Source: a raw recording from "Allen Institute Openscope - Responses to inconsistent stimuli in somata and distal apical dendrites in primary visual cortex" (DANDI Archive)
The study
Mice were habituated to repeating visual sequences with consistent features; inconsistent events were then introduced during two-photon imaging of pyramidal neurons in primary visual cortex, in cell bodies or distal apical dendrites of layer 2/3 or layer 5. The collection was made to ask how each compartment responds and whether this changes with experience.

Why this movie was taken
One of 50 sessions from 13 mice, not chosen for its content; session 1 of 3 for awake, head-fixed male 433451 (Rbp4-Cre_KL100;Camk2a-tTA;Ai93, 101 days). Layer 5 distal apical dendrites, 20 µm deep, express GCaMP6f (brighter when calcium rises). Left: fluorescence. Right: dF/F against each pixel's median in this clip, 0 to +170%. Pixels 1.04 µm. 160 frames over 47.58 s, each averaging 9 raw frames (about 0.3 s, roughly one image presentation), so faster changes are blurred. Motion-corrected by the authors, lightly smoothed; no bleaching correction. Images A, B, C, D then grey, 0.3 s each, repeat every 1.5 s from 0.8 s; an inconsistent image replaces D at 13.7 and 15.2 s. Running velocity is 0 throughout; pupil is smallest at about 26-34 s (0.27-0.28 mm) and widest at 38-42 s (0.50-0.51 mm).

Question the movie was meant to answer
Does dendritic calcium change during the sequences, at the inconsistent images, or with the animal's state, and if so where and when?

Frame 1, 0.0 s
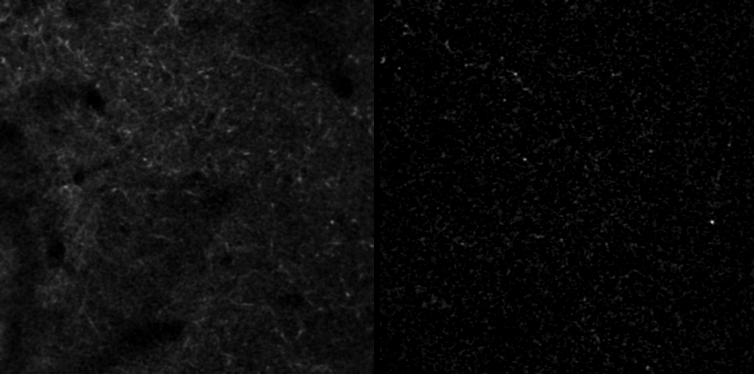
The thin processes here are the outermost apical tuft branches of layer 5 pyramidal neurons, which lie in layer 1 about 20 µm deep, while their cell bodies sit hundreds of micrometres below. Crossing branches from many neurons form the mesh, and the dark round and elongated gaps are probably blood vessels, which contain no GCaMP6f. In layer 1, tufts are known to receive feedback from higher cortical areas, higher-order thalamic input and neuromodulators. Calcium enters them through NMDA receptors and voltage-gated channels, during local synaptic events, dendritic spikes or action potentials spreading back from the soma. A local input could therefore light up a spot or one segment, whereas a tuft-wide spike should light up many branches together.

The experiment asks whether this calcium follows the expected A-B-C-D sequence, an inconsistent image, or the arousal of a stationary mouse, with pupil size as a guide.

At the start most of the tuft network is near its baseline. dF/F is raised only in scattered points and one short, broken chain in the upper part of the field, probably a stretch of a single dendrite that is active or still recovering. Isolated points could be spines, small dendrite cross-sections or noise. The resting mesh mainly shows indicator expression, not activity.

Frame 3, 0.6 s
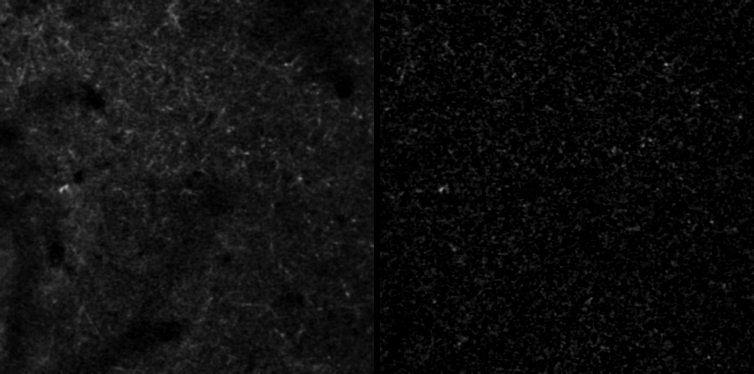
Calcium is rising in one small patch of tuft beside a small vessel on the left side of the field, on top of a faint rise of the whole mesh. The patch is bright in both fluorescence and dF/F at 0.6 s, having been inconspicuous in dF/F at 0.3 s. Confined to several micrometres, it fits local synaptic input to a short dendritic segment, or a branch crossing the imaging plane whose wider activity lies out of view. A weaker spot also appears on a thin process at the upper right, but it is too faint to call a separate event.

The diffuse fluorescence between resolved branches climbs by about 10% from 0.0 to 0.3 s and stays up at 0.6 s, while no other branch stands out strongly. It probably sums weak calcium in many fine, unresolved tuft processes above and below the plane.

The broken chain seen at the start had mostly faded by 0.3 s, which is fast but plausible for the tail of a GCaMP6f transient. The new patch appears around the end of a grey period or the start of image A, so one occurrence cannot tie it to the stimulus.

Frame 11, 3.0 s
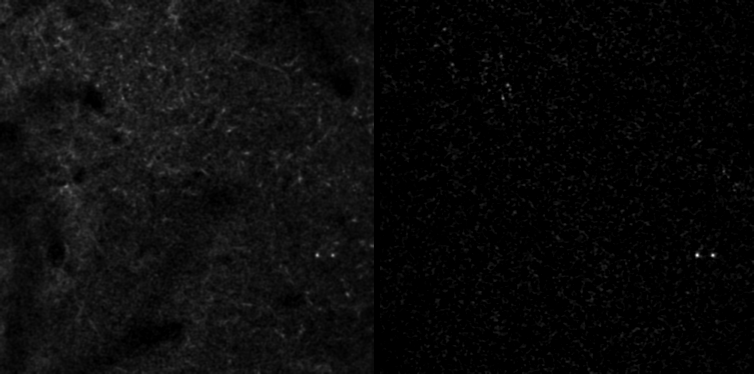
Separate sets of tuft branches are firing brief calcium transients in turn, rather than the whole network rising together. At 0.9 s, dF/F jumps in several segments at once: thin branches at the upper left, forked pieces at the upper right and compact spots near the right edge. Their simultaneous rise over tens to hundreds of micrometres fits a tuft-wide dendritic spike or back-propagating action potentials, in one neuron or several co-active ones. Most are near baseline by 1.5 s, as expected of GCaMP6f.

A spot at the upper-left corner follows at 1.2-1.5 s, then a weaker beaded process on the right at 1.8-2.1 s, whose beads could be spines or axonal boutons. At 2.4 s a second multi-branch event lights a group of segments across about 150 µm of the left side and top of the field, using different branches from the 0.9 s burst. It is already fading at 2.7 s, when two spots about 16 µm apart on the right brighten together. They are dimming at 3.0 s and are probably two cross-sections of one tuft passing through the plane.

The 0.9 and 2.4 s bursts both fall close to image A's onset, but they recruit different branches and the later transients come at other times, so sequence locking is not yet shown.

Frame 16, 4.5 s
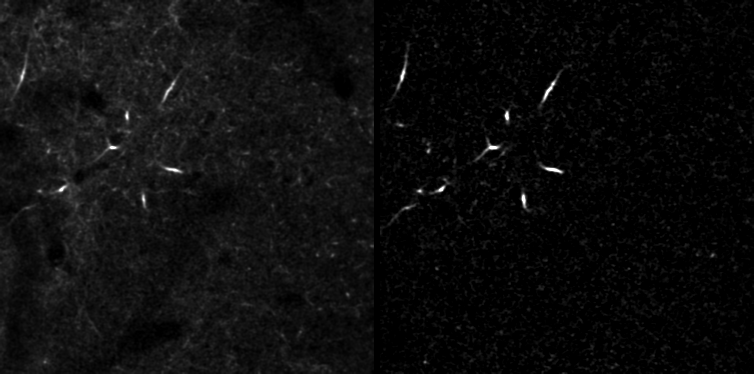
A tuft-wide calcium event, probably in a single layer 5 neuron, dominates this interval. At 4.2 s several separate segments rise faintly together, and by 4.5 s these and further branches are strongly bright, including a forked branch point and pieces scattered around it over about 200 µm. Many point roughly outward from a common region, as expected if the thin imaging plane cuts one tuft whose links lie above or below it. The shared rise favours a dendritic calcium spike or back-propagating burst over separate local inputs. Its direction of spread cannot be resolved at 0.3 s, and a few co-active neurons remain possible. The rest of the mesh stays near baseline.

The paired spots also brighten again at 4.2 s and fade by 4.5 s, supporting a shared source. They return 1.5 s after 2.7 s, near image B both times, but two occurrences are only suggestive. The large event begins around image B, unlike the 0.9 s burst near A.

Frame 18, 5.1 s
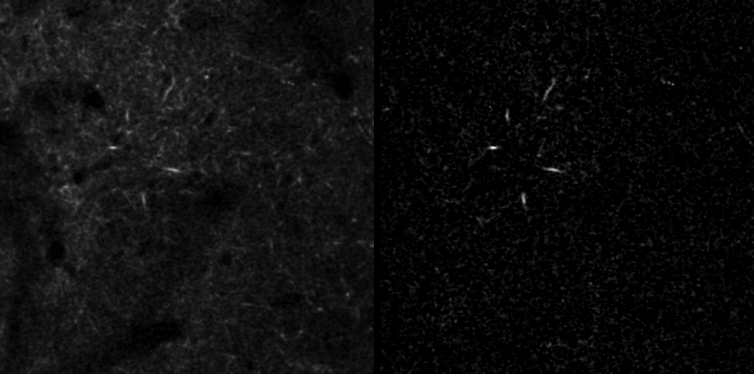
The tuft-wide event is ending, but its branches clear calcium on two schedules. By 4.8 s the branches on the left side of the group, including the long upper-left process, have dimmed sharply, while the central fork and the four segments around it stay strongly bright. Those central pieces then fall together by 5.1 s, leaving weak remnants.

Their shared decline supports a common source for the central set. The early loss on the left weakens my single-neuron reading: those branches may belong to a second neuron that fired at about the same time. Alternatively, thinner branches of one tuft may extrude calcium faster, or the central branches received more calcium or a further spike; saturation of dF/F hides their exact peak.

The fall spans image D and the start of grey, but it mainly reflects calcium removal and GCaMP6f kinetics, not a response to either. At 5.1 s a faint row of spots at the upper right, perhaps spines or boutons, brightens separately.

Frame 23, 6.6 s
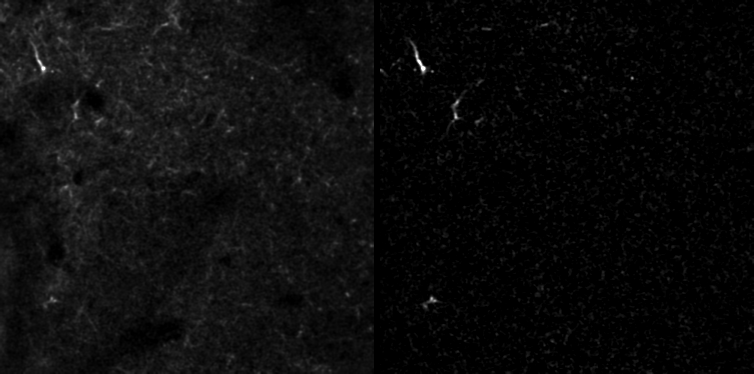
Different layer 5 tuft elements fire in turn as the previous event ends. The central branches fall to near baseline by 5.4 s, so their synchronous calcium load has cleared. At 5.7 s two neighbouring spots in the upper middle of the field rise strongly with a few weaker pieces below them, stay high at 6.0 s and fade by 6.3 s. They lie about 230 µm from the right-hand pair that fired at 2.7 and 4.2 s, which stays at baseline now. A different tuft, or another part of a wide one, is therefore active. Its B timing matches the earlier pair's, but the earlier pair itself did not respond to this B, so a fixed image response of that pair is not supported.

By 6.6 s, around grey onset, a long upper-left process, a forked branch beside a vessel and a compact patch far below brighten together. This could be one wide tuft spiking or several co-active neurons. Weak beads at 6.0-6.3 s flank the end of that upper-left process; they could be its local synaptic input sites, but more likely belong to a separate beaded axon or dendrite crossing there.

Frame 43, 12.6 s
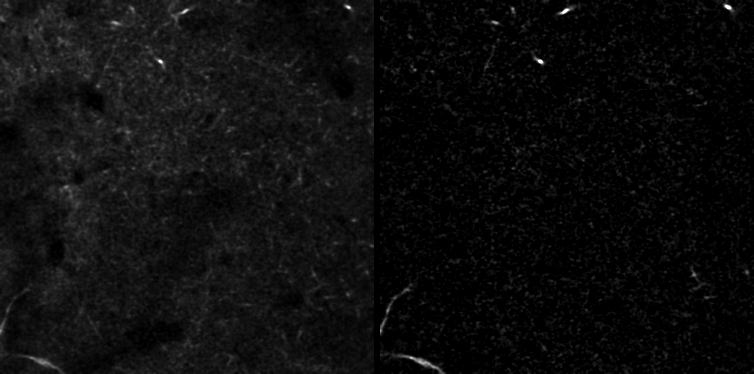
Sparse activity keeps passing between groups of branches, ending in a staggered calcium rise across the field. The elements active at 6.6 s have cleared by 7.5 s, when weaker segments left of centre brighten together. At 8.1 s a short fork at the upper right rises strongly with a thin row of beads right of centre. At 8.7 s two pieces right of centre do so, at 9.9 s an upper-left branch and its neighbour, and at 10.2 s a compact spot near the top. Each is gone within about a second, and the branches are almost silent at 9.6 and 12.0 s.

The right-hand spot pair of 2.7 and 4.2 s is silent at every image B here, so any B response of that pair is unreliable. Beneath these events, the diffuse mesh fluctuates by a few percent with the sequence, higher around B and grey than around A and C, as weak calcium in unresolved processes would.

From 12.3 s, around image D, short upper segments and a tight lower-right cluster fire together. The cluster has nearly faded by 12.6 s, just as two long lower-left branches become bright. Hundreds of micrometres of separation and this different timing favour several co-active layer 5 neurons over one tuft. The event precedes the first inconsistent image at 13.7 s, so it cannot be a response to it.

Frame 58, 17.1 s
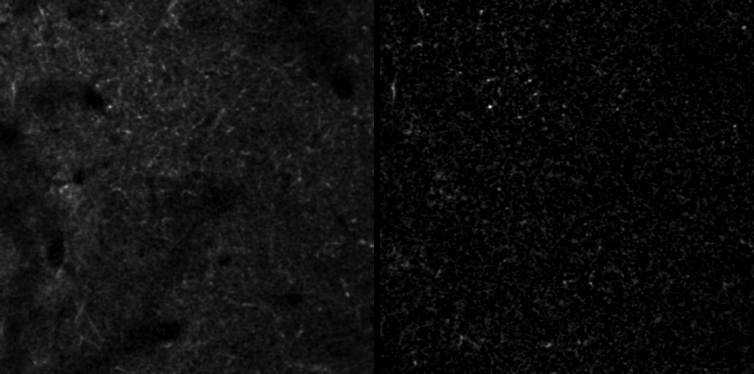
Several tuft groups fire in sequence around the first inconsistent image, but nothing here yet marks any of them as a surprise response. At 12.9 s, before that image, four compact segments left of centre fire while the two long lower-left branches are still bright; nearly all have cleared by 13.2 s. At 14.1 s, about 0.4 s after the image's onset, a curved branch and an oblique one left of centre are bright, with small pieces between them. Other upper-left spots follow at 14.4 s and an edge segment at 14.7 s. The spread and changing membership fit a few neurons firing in turn. After the second inconsistent image only weaker, short segments appear at 15.3-15.6 s, apparently different branches. The diffuse mesh also rises no more than in ordinary cycles after the first image, and hardly at all after the second.

The right-hand spot pair of 2.7 and 4.2 s fires weakly again at 16.2 s, at image B, after more than seven silent cycles, so any B response is intermittent.

A diffuse lower-left strip stays raised from about 14 to 16.2 s, outlasting single transients. It fills a dark, vessel-like band while the field moves laterally by less than 0.3 µm, so a vessel change or a local focus shift is more likely than dendritic spiking. By 17.1 s resolved activity is weak and scattered, although the diffuse mesh is briefly raised.

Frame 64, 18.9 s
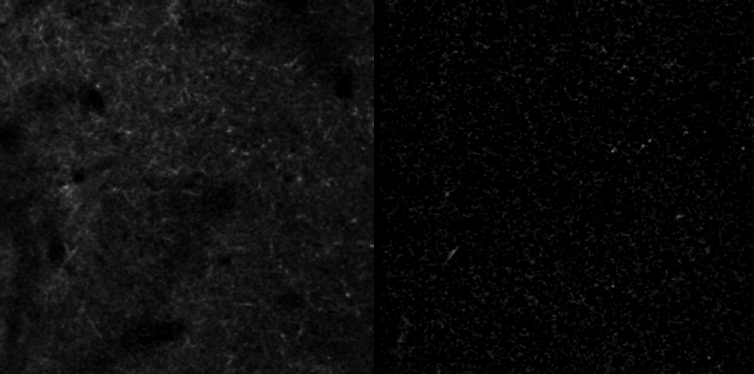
Layer 5 tufts are now in a sparse phase, with single branches showing short calcium rises and no coordinated event. The upper-left edge segment active at 17.1 s fades by 17.7 s. A compact spot near a vessel declines more slowly and is weak by 18.0 s; that could mean repeated input or slow calcium clearance in a spine or small cross-section, but its source is unclear.

At 18.3 s, around expected image D, a short lower-right segment brightens with a nearby spot and is gone by 18.6 s. A separate piece above them outlasts it, remaining visible at 18.6 s. A thin process of roughly 50 µm left of centre then rises faintly during grey. At 18.9 s a different oblique segment beside a vessel follows, with a few faint beads right of centre. Such pieces could be local dendritic input, but in sparsely labelled V1 layer 5 tufts only about 3% of transients were confined to one branch (PMC6974354), so tufts sampled briefly by the plane are the likelier reading.

The right-hand spot pair is silent at image B at 17.7 s. The diffuse mesh signal, raised at 17.1-17.7 s, returns close to its usual level by 18.0 s, so nothing suggests a lasting field-wide rise after the two inconsistent images.

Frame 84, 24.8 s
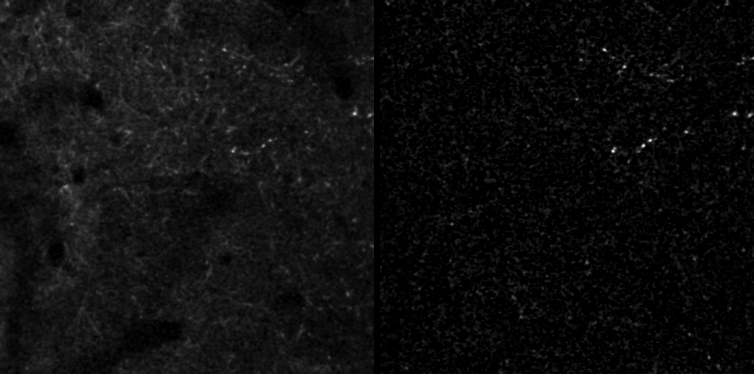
After several sparse seconds, two sources on the right side of the field become active one after the other. At 24.2 s, around image D, two neighbouring spots at the right edge jump to intense dF/F and stay there at 24.5 s. By 24.8 s, around image A's onset, they are already dimming while a row of beads along a thin process right of centre, and a beaded chain above it, brighten. The lead of about half a second means that the spots and beads are unlikely to share a single spike; they are probably different neurons or processes. The beads could be dendritic varicosities, spines or boutons of labelled layer 5 axons, and lit in the same places at 8.1 s near grey onset. They are silent at 21.8 s, another A onset, so A-locking is unreliable.

Between 18.9 and 24.2 s, activity stays brief and local. Two spots at the lower right fire at 19.2 s, short right-hand segments at 22.1-22.4 s, and a compact spot with two short segments at 22.7 s, near image D. The diffuse mesh then rises by about 10% at 23.0 s, in grey, with almost no resolved branch active, which fits weak calcium in many fine processes.

The diffuse lower-left strip recurs at 19.8-22.1 s without inconsistent images, supporting a slow vessel or local tissue change.

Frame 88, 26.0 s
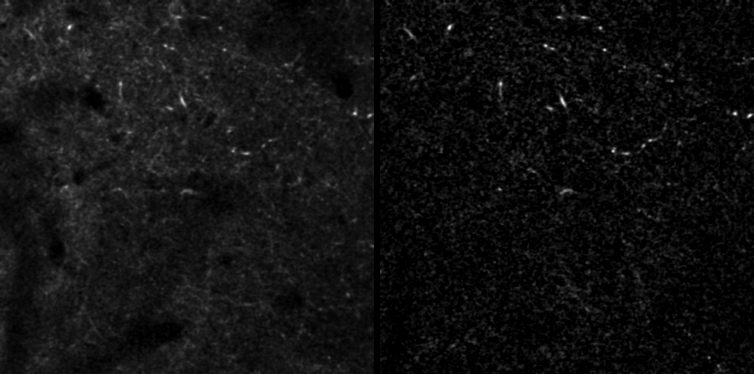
Two sets of layer 5 tuft processes fire in quick succession, one of them for the second time. The beaded group from 24.8 s clears by 25.4 s. At 25.7 s, around expected image D, about eight separate segments and spots across the upper-left part of the field jump from baseline to strong dF/F together. Their spread over more than 150 µm fits one wide tuft spiking, or several co-active neurons, better than local input.

At 26.0 s, near grey onset, this set is already declining while the beaded process, its upper chain and the right-edge spots rise again. This time they rise together, although the spots led the beads by about half a second before, so co-active neurons fit better than one source. The return of the beads outside image A also weakens A-locking. A curved segment lower down joins them.

The diffuse mesh climbs by about 17% from 25.4 to 26.0 s. Lateral shift is under 0.3 µm and the resting mesh matches its usual pattern, so widespread weak calcium in unresolved tufts explains it better than a focus change. The pupil is nearing its smallest, so low arousal silences neither the resolved branches nor the wider tuft population, but one episode cannot show that it drives them.

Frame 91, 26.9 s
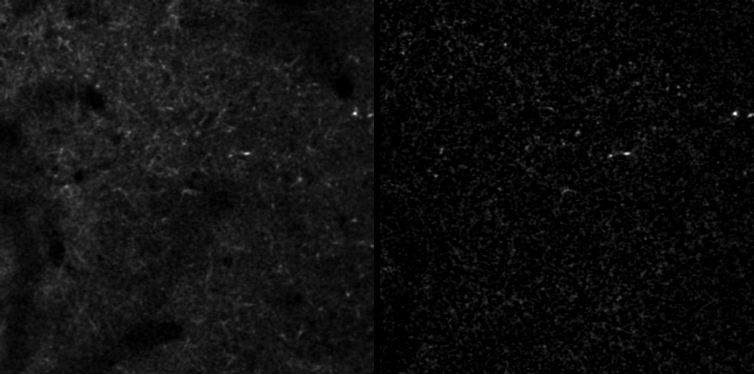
A compact set of layer 5 branches now fires strongly as the upper-left set falls silent, so calcium passes between separate groups rather than rising across the network. At 26.3 s the curved segment, now hook-shaped, a short piece above it, a thick segment on the beaded process and the two right-edge spots are all intensely bright. Sharing this timing over about 200 µm fits one tuft carrying a dendritic spike or burst. However, the edge spots fired at 24.2-24.5 s without the hook, the short piece or the thick segment, so at least two co-active neurons are as likely.

The neighbouring beads instead fade while the thick segment brightens, so a thin beaded process may cross a separate dendrite there.

By 26.9 s the short piece is nearly gone and the hook faint, while the thick segment and edge spots stay brighter, perhaps through slower clearance. The weak rise at 26.0 s, in grey, precedes image A at about 26.3 s, so A did not start this event.

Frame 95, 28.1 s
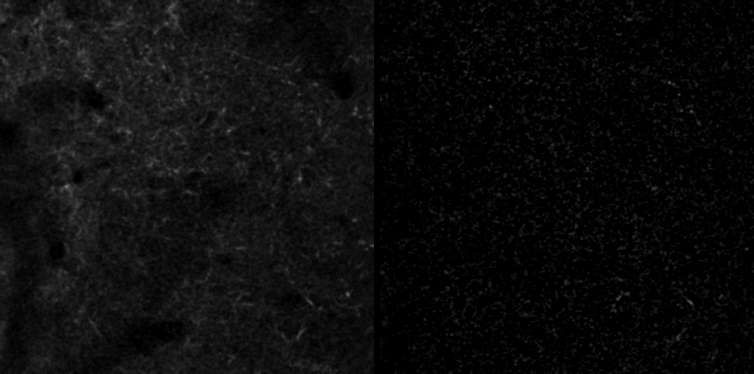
Another group of tuft branches fires and clears within about half a second, so activity keeps passing between local sets while the pupil is near its smallest. The edge spots and thick segment have almost cleared by 27.2 s, around the change from image C to D. A compact oblique piece beside a vessel, a short segment and a thinner process between them then brighten with a fainter arc nearby. Rising together over about 100 µm, they fit a dendritic spike or burst in one tuft, though co-active neighbours remain possible. The thin process fades most by 27.5 s and the rest is nearly gone by 27.8 s; a small compartment may clear calcium faster, or may simply have received less.

By 28.1 s, near the change from A to B, a separate lower-right set of short branches is weakly raised, and a faint beaded row at the upper right shows flickering spots. Both are too weak to call spikes. Low arousal still permits brief, branch-specific events, with no clear sequence locking.

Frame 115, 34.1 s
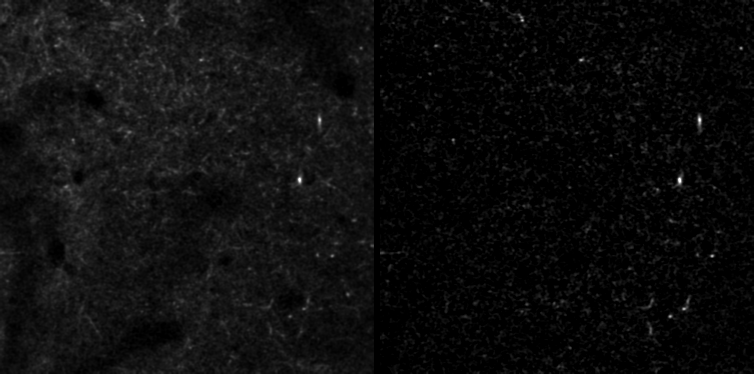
Layer 5 tufts pass through a mostly quiet phase while the pupil is smallest, broken by brief events in changing branches. At 29.0 s, near grey onset, several upper-middle segments, a compact oblique piece and a patch beside a left-hand vessel are bright together. At 29.3 s they have dimmed and a single process of about 40 µm on the left, silent before, fires strongly alone. This fits one neuron or group followed by another. Nearly all have cleared by 29.6 s. The upper-right beads seen at 28.1 s then peak at 30.2-30.5 s around image D, with pieces at the upper-left edge, and the field is almost silent at 31.1 s.

A small upper spot near the 29.0 s group is raised from about 31.7 s through 34.1 s. A spine, bouton or short segment there may receive repeated local input.

By 34.1 s, around the A-to-B change, two compact spots on the right jump from baseline to intense dF/F and probably share a spiking tuft cut by the plane. Weaker lower-right branches rise too, and the right-hand pair of 2.7 s is faintly raised from 33.5 s, before this B, which argues against B triggering it. The rise comes as the pupil's smallest phase ends, but one event cannot establish a link to arousal.

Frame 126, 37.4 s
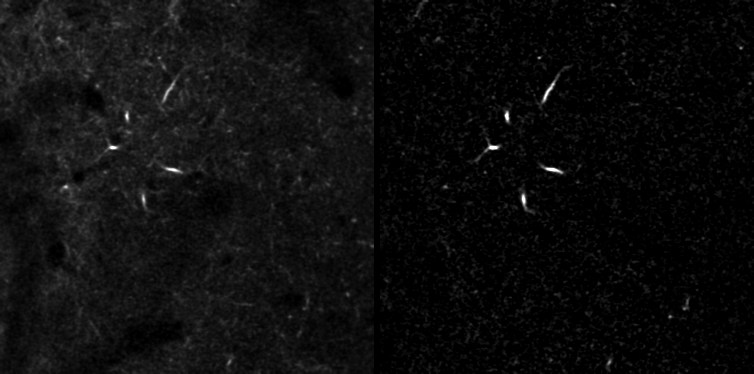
Separate layer 5 tuft groups keep firing in turn as the pupil heads toward its widest. The two right-hand spots intensify by 34.7 s, weaken together by 35.3 s and are gone by 35.6 s, fitting a shared source. At 34.4-34.7 s the upper-middle spot pair of 5.7 s also returns, with two pieces at the upper left. Two neighbouring pieces at the bottom edge then rise at 35.6 s, peak at 35.9 s and are nearly gone by 36.5 s, when another bottom-edge segment fires. At 36.8 s two long lower-left branches brighten with scattered upper pieces. These are the long branches of 12.6-12.9 s, now near image A rather than grey and without the lower-right cluster that preceded them, so that cluster was probably another neuron.

By 37.4 s, near image C, a fork and four segments around it are intensely bright across about 150 µm, after a faint start at 37.1 s. They are the central set of 4.5-4.8 s, now without its left-side partners. That favours one tuft spiking, with the left branches from another neuron. Both events fall around B-C, but the many intervening cycles lacked one. Dilation may favour this activity, but similar bursts occurred with a small pupil.

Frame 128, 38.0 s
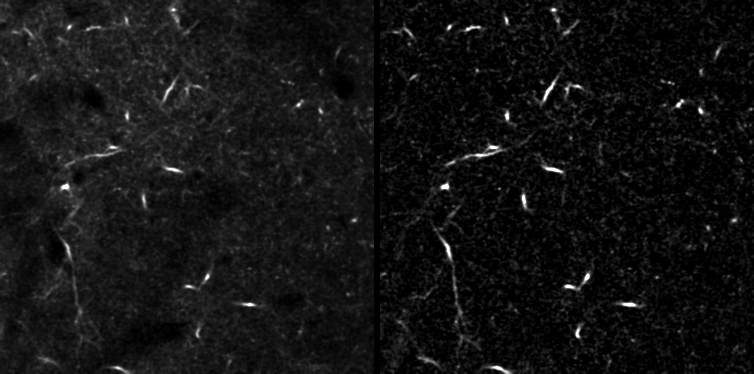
Many layer 5 tufts are now joining in within about half a second, giving the broadest co-activation so far instead of one group replacing another. While the central set stays bright, a long process beside the fork, a compact patch and a long lower-left branch next to a vessel light up by 37.7 s. A lower-middle V-shaped piece and its neighbours start then and intensify by 38.0 s, when separate segments across the top, right and bottom edge also appear.

This stepwise recruitment over more than 400 µm implies several neurons spiking, probably through shared input or raised excitability. The left process rising after the fork supports its having a separate source. Faint speckle also rises field-wide, fitting neuropil activation, though a small focus shift could add to it.

The timing spans C to grey, but most cycles lacked such recruitment. It coincides with the pupil reaching its widest without running, so arousal, perhaps via noradrenaline or acetylcholine, is a plausible driver, but this is one episode.

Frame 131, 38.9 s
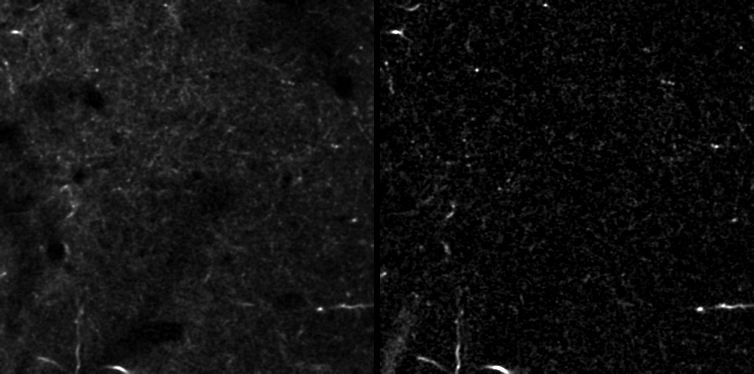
The broad co-activation peaks and largely collapses within about half a second, while the pupil stays wide, so arousal may help trigger these bursts but does not hold the tufts active. By 38.3 s, around grey to image A, the recruited set is at its widest: thin left-hand branches, the lower-left fork and a tight cluster of right-hand spots have joined, while the central fork and its segments are already dimming. That order supports several neurons spiking with staggered timing.

By 38.6 s the active area has halved. A process at the lower-right edge then rises and stays bright at 38.9 s, along with bottom-edge segments, an upper-left segment and a thin lower-left process. These are probably other tufts still spiking or clearing calcium more slowly.

Beside the oval lower-left vessel, one branch dims while an oblique neighbour brightens, which looks like a change of shape but fits two processes firing at different times. That vessel and most others keep their size within about 10% and the field shifts sideways by under 0.3 µm. Only dark bands along the left edge fill in, as if a vessel there narrowed or that margin moved locally. A small axial shift may have added thin branches, but it does not explain the strong, sequential recruitment.

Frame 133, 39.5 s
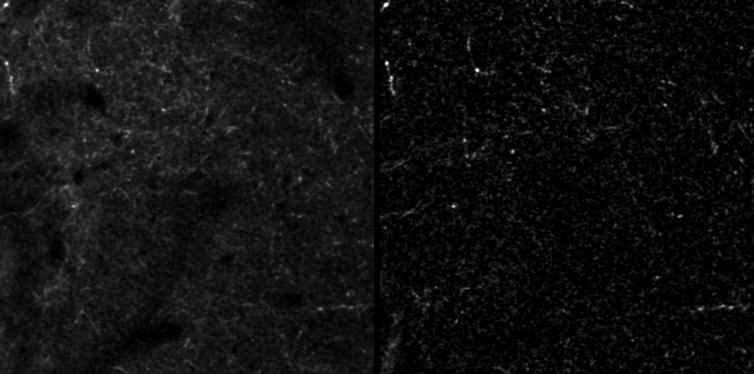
The strongly active tufts are now clearing their calcium, and a weaker, finer set of processes takes over while the pupil stays wide. The bottom-edge segments and thin lower-left process dim sharply by 39.2 s and are almost gone at 39.5 s. The lower-right process also drops by 39.2 s but keeps a beaded remnant, so its later start probably accounts for its later clearance. The bright upper-left segment lasts until 39.2 s, then disappears.

Meanwhile a beaded process at the left edge strengthens through 39.5 s. A compact upper spot, bright throughout, becomes joined to a thin process above it, suggesting that it is a varicosity or crossing on that branch rather than an isolated spine. Faint points and wavy threads also appear across the upper half around the change from image D to grey. They could be weak tuft or axonal activation, but their thinness and slight changes in vessel outlines make a focus shift a real alternative. Wide-pupil arousal therefore does not sustain strong spiking.

